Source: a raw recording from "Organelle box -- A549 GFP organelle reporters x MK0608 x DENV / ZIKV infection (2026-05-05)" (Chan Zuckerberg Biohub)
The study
Live A549 human lung adenocarcinoma cells carry one GFP organelle marker and one mCherry virus reporter. Wells combine MK-0608, an inhibitor of viral genome replication, or its solvent DMSO with no infection or infection by dengue or Zika virus.

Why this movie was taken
It is one field of many in a collection comparing organelles and reporter across drug and infection arms. This well is uninfected, with 30 µM MK-0608; well B2 is its uninfected DMSO counterpart. Top left: GFP-SEC61B (endoplasmic reticulum). Top right: label-free phase, one plane. Bottom left: mCherry pAL40, a dengue infection sensor; from general knowledge, such sensors are anchored in the endoplasmic reticulum and enter the nucleus once cut by the viral protease. Bottom right: merge, GFP green, mCherry magenta. Spinning-disk confocal; 4 frames at 0, 6, 12 and 18 h after the first frame; 0.353 µm per pixel. GFP is a maximum projection that may not span the cells' depth; gamma 0.7, fixed contrast, bright parts can saturate; no bleaching, drift or focus correction. Cells can move, divide or detach unseen between frames. Nobody selected this field for an event.

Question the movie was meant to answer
Without virus but with the drug, do the cells, their SEC61B signal and the sensor's location and brightness change over 18 h, and if so how?

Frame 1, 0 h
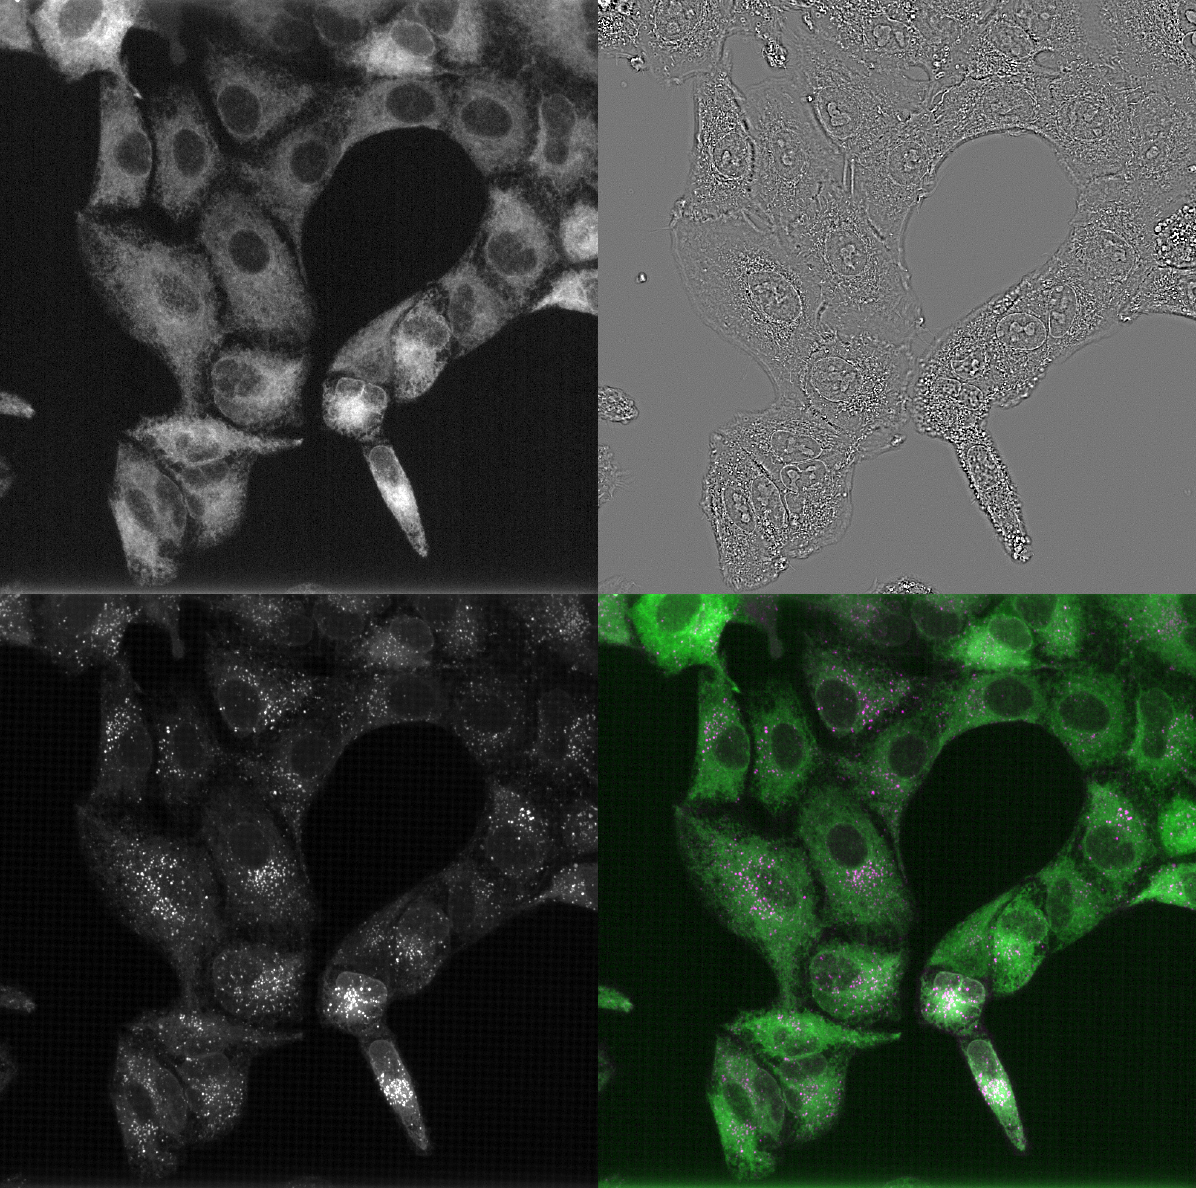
The A549 cells are spread as a cohesive but incomplete epithelial sheet, with the sensor mostly outside their nuclei, as expected without a viral protease. GFP-SEC61B, a subunit of the channel that passes new proteins into the endoplasmic reticulum (ER), marks a fine network that is dense around each nucleus, thins toward the cell edge and continues into the nuclear envelope as a rim. Phase shows intact nuclei with prominent nucleoli in flat cells bordering open gaps.

The mCherry sensor forms a faint reticular background and nuclear rims, consistent with ER anchoring, plus many bright, mostly perinuclear puncta. These are probably lysosomes or autophagic bodies, because mCherry survives acid and proteolysis, though aggregates are possible. Two compact cells at the tip of one strand are bright for both reporters; their ER may simply be stacked in a thicker cell, or they may express more of each.

MK-0608 is a nucleoside analogue whose triphosphate terminates RNA chains made by the flavivirus polymerase. With no such polymerase here, the well tests whether the drug alone disturbs growth, ER or sensor. Nuclear mCherry appearing later would mean leakage or nonspecific cleavage. The time since drug addition is not given, so this frame may not be an untreated baseline.

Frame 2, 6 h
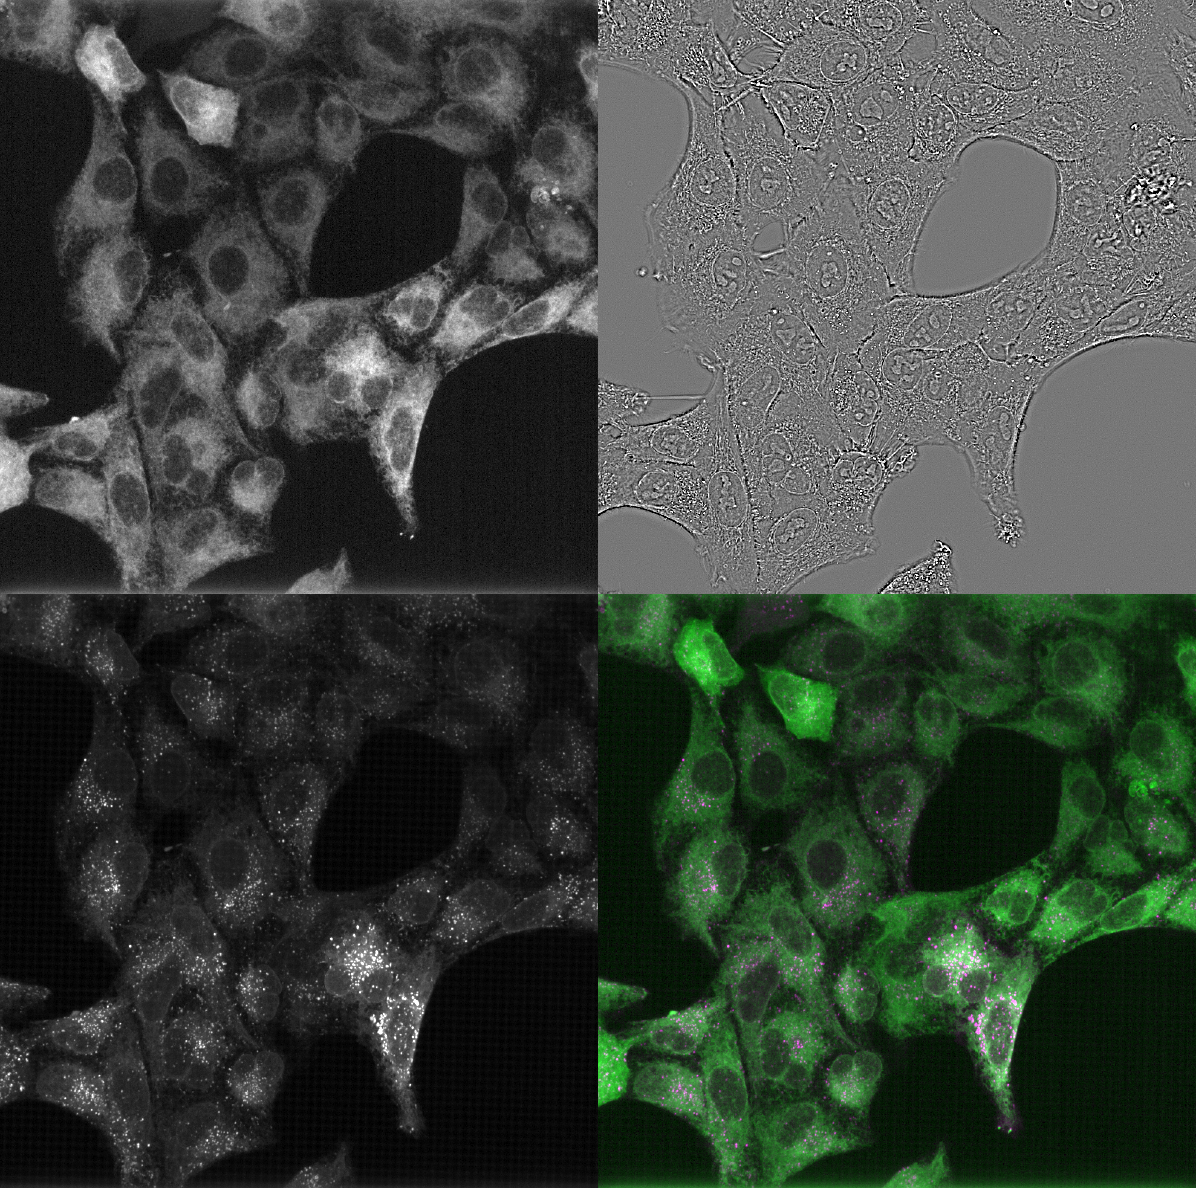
The sheet is remodelling and consolidating, so the drug has not stopped these cells from spreading or migrating. The strand and the neighbouring sheet now meet over a broad front, and the gap they enclose has shrunk from about 2,400 to 1,500 µm². Nuclei are more numerous, from division, immigration or both; no mitosis was caught.

The two compact cells at the strand tip, if position identifies them correctly, have flattened: one is now broad, with two nuclear profiles as at 0 h, the other wedge-shaped with a trailing tail. The wedge's brightest ER has dimmed by about a quarter as it spread, which fits ER stacked in a thicker cell. Yet both cells keep about twice the field's typical SEC61B signal although flatter, so they probably also express more of it. Their mCherry puncta remain unusually bright and some look larger, suggesting they also carry more sensor, probably accumulated in lysosomes.

Nuclei elsewhere still exclude mCherry, giving no sign of sensor cleavage, and the ER keeps its network and nuclear rims. At one edge, a refractile clump with bright SEC61B blobs may be a dying cell or its remains; a vesicle-filled body already stood near that edge at 0 h, so this need not be a new death, and one clump does not indicate drug toxicity.

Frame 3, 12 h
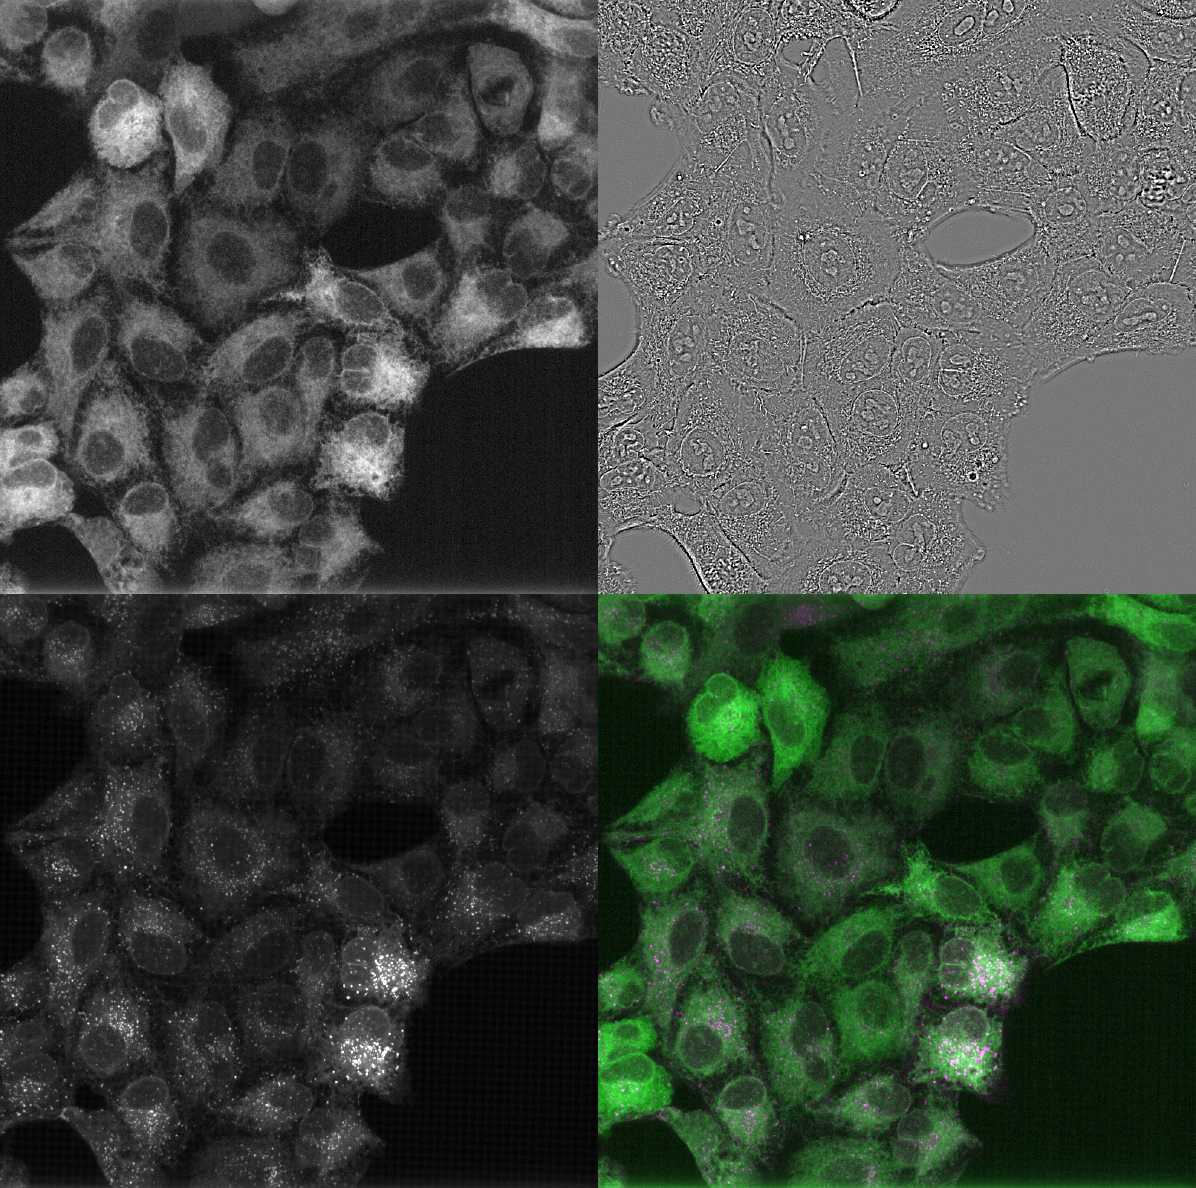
The sheet keeps closing its gaps and at least one cell is dividing, so 30 µM MK-0608 has blocked neither migration nor entry into mitosis. Near the top of the sheet, a cell has lost its nuclear envelope rim and nucleoli; SEC61B fills it around an irregular central bar, as when ER is excluded from the spindle and the chromosomes gathering at a metaphase plate (seen with the same marker in PMC9066052). The enclosed gap has shrunk to a narrow ellipse of about 300 µm² as its bordering cells advanced.

The two sensor-rich cells, followed by their puncta, now sit one beside the other at the free edge with rounder outlines, and the tail is gone. Their SEC61B has hardly changed and is still about twice the field's typical level, so their brightness is not simply a matter of how flat they are; higher expression or denser ER probably contributes. The upper cell still shows two nuclear profiles pressed together, either two nuclei or one deeply cleft. The broad cell noted at 6 h may have been two overlapping cells, since its sensor-poor part now seems to belong to a neighbour.

Interphase nuclei still exclude mCherry; the haze over the sensor-rich nuclei appears in SEC61B too, so it is probably overlying ER, not cleaved sensor.

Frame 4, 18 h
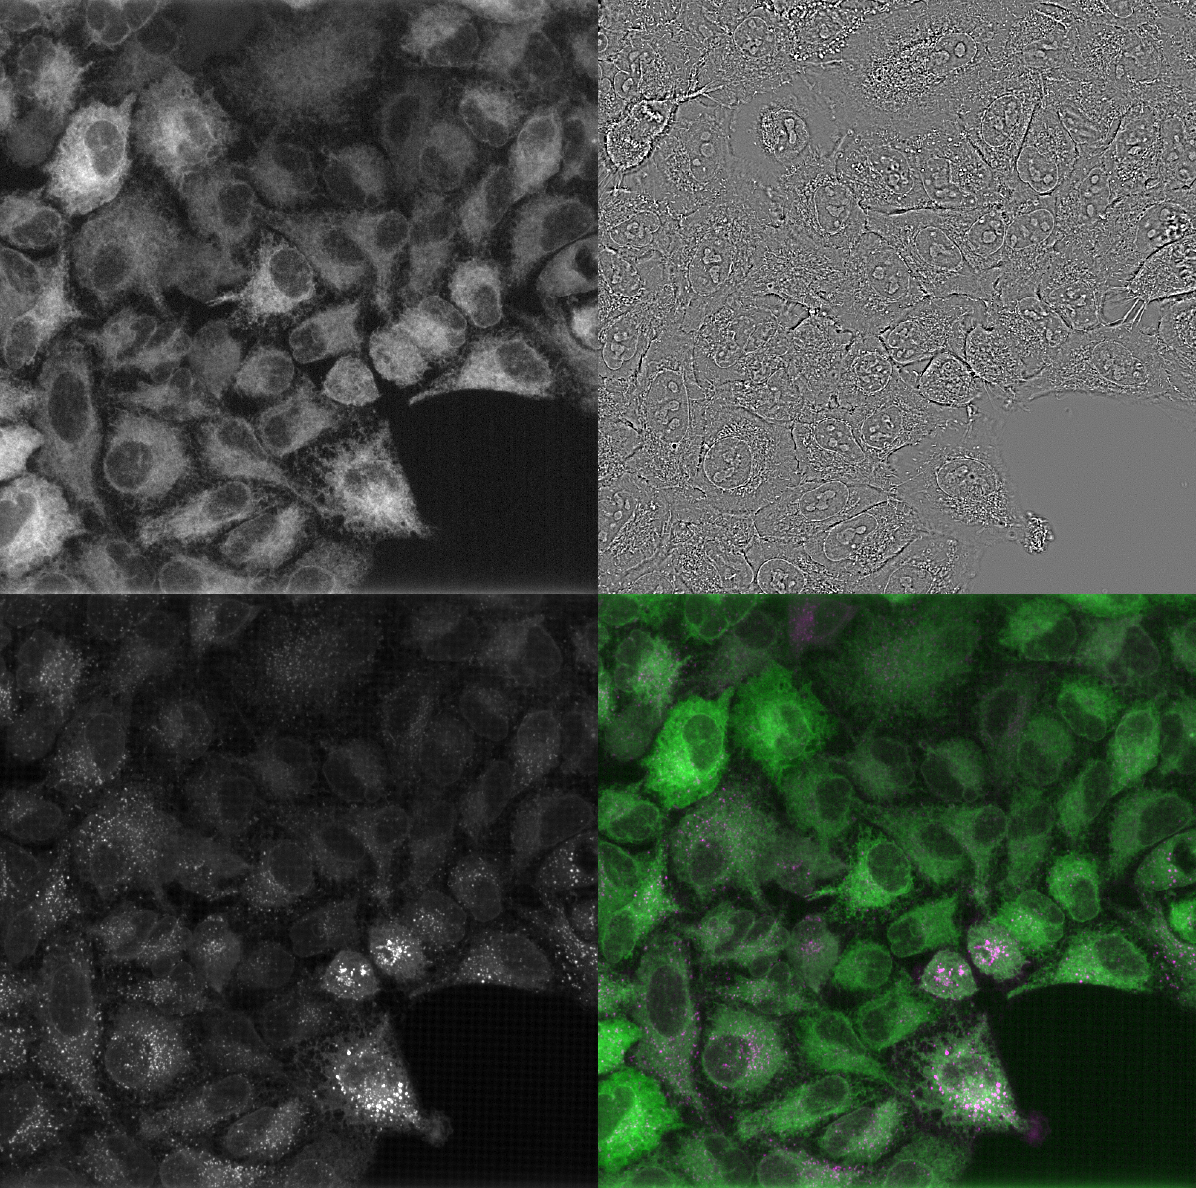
The sheet has become nearly confluent around one remaining free edge, so the cells are still spreading and accumulating under MK-0608. Cells now occupy the elliptical gap and the spaces along the left margin, and the remaining edge has advanced. Cells are probably still dividing: near the upper left margin a refractile, dumb-bell-shaped cell with retraction fibres shows no SEC61B nuclear rim, as in late mitosis, and a rounded cell cut by the right margin has a rimless ER-free zone that could be a spindle region. The earlier metaphase-like figure is gone and its area holds interphase nuclei, consistent with completed mitosis, but daughters cannot be assigned.

There are now three sensor-rich cells instead of two: one spread into a polygon with a loose peripheral ER network, and two small compact neighbours, each with clustered puncta. The upper cell probably divided and shared its puncta between daughters, though the division went unseen; together the compact pair holds roughly three-quarters of the mCherry that cell had at 12 h. The pair is no brighter for SEC61B than the spread cell, again arguing that thickness alone does not set ER brightness.

A refractile, mCherry-positive clump at the pointed end of the spread cell may be shed or retracting cell material, or cell remains.

Nuclei still exclude the sensor, so there is no sign of cleavage over 18 h.

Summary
These uninfected A549 cells grow as an epithelial sheet that spreads by migration and adds cells by division. SEC61B marks an ER continuous with the nuclear envelope. The sensor shows a faint ER-like network and rims, plus perinuclear puncta that are probably lysosomal or autophagic.

At 0 h the sheet was open, with a large gap and a strand, barely touching the neighbouring sheet, that ended in two compact, sensor-rich cells. By 6 h strand and sheet had joined broadly and the tip cells had flattened. By 12 h the gap was a narrow ellipse and one cell looked like metaphase. By 18 h the ellipse had filled, nuclei had risen from about 30 to nearly 60, many cells were more tightly packed, two cells looked mitotic, and three sensor-rich cells stood where two had been. Division probably contributed, but immigration cannot be excluded. The sensor-rich cells kept about twice the field's typical SEC61B signal through changes of shape, so expression or ER density probably matters more than thickness.

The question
Partly answered. Under the drug, cells moved, filled gaps and entered mitosis. The area without SEC61B signal fell from 45 to 11%; in three DMSO fields it fell from 35–47 to 11–21%, also with mitotic figures, so no gross block to spreading or division is evident. SEC61B kept its network and interphase nuclear rims, with little field-wide change in brightness. The sensor stayed largely outside interphase nuclei (median about 0.6–0.7 of the cytoplasmic signal in every frame), so visible cleavage did not occur.

The sensor did change in its puncta. Outside the sensor-rich cells, the brighter puncta lost about half their intensity by 18 h, while the diffuse sensor signal and ER sharpness held steady, so whole-channel bleaching or defocus is an unlikely sole cause. Puncta also dimmed in all three DMSO fields, by about 25–37%, against 32–64% in two other drug fields, so dimming itself is not specific to MK-0608. A steeper loss with drug is possible but unproven: there is one well per arm, fields are not independent, and the steepest fall was in the most crowded field. Dilution by division, turnover or incoming dimmer cells could explain it. There is no pre-drug frame, and modestly slowed growth cannot be excluded.

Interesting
1. Bright puncta persist in a few neighbouring cells for 18 h, and the later compact pair both carry them, while puncta elsewhere dim. Sensor may accumulate in degradative compartments and pass to daughters. Persistence is fairly sure; identity and inheritance are guesses. Test with LAMP1 or LysoTracker, bafilomycin, and imaging every 10 minutes.

2. A refractile clump sits at the pointed end of what is probably the same sensor-rich cell at 6 h and again at 18 h, with mCherry both times, but not at 12 h. Recurrence at the pointed end favours material shed or gathered during retraction over remains of a dead cell; confidence is low. Test with faster imaging, a membrane dye and a death marker.

3. Some cells show paired or lobed nuclei, including the upper sensor-rich cell at 0, 6 and 12 h, before the compact pair at 18 h. Two profiles lasting 12 h favour a binucleate cell or one deeply cleft nucleus over a division just finishing; overlap by a neighbour is also less likely, and confidence is moderate. DMSO fields contain multinucleate-looking cells too, so this need not be a drug effect. Test with a DNA label, a membrane label and z-stacks, counting against DMSO.

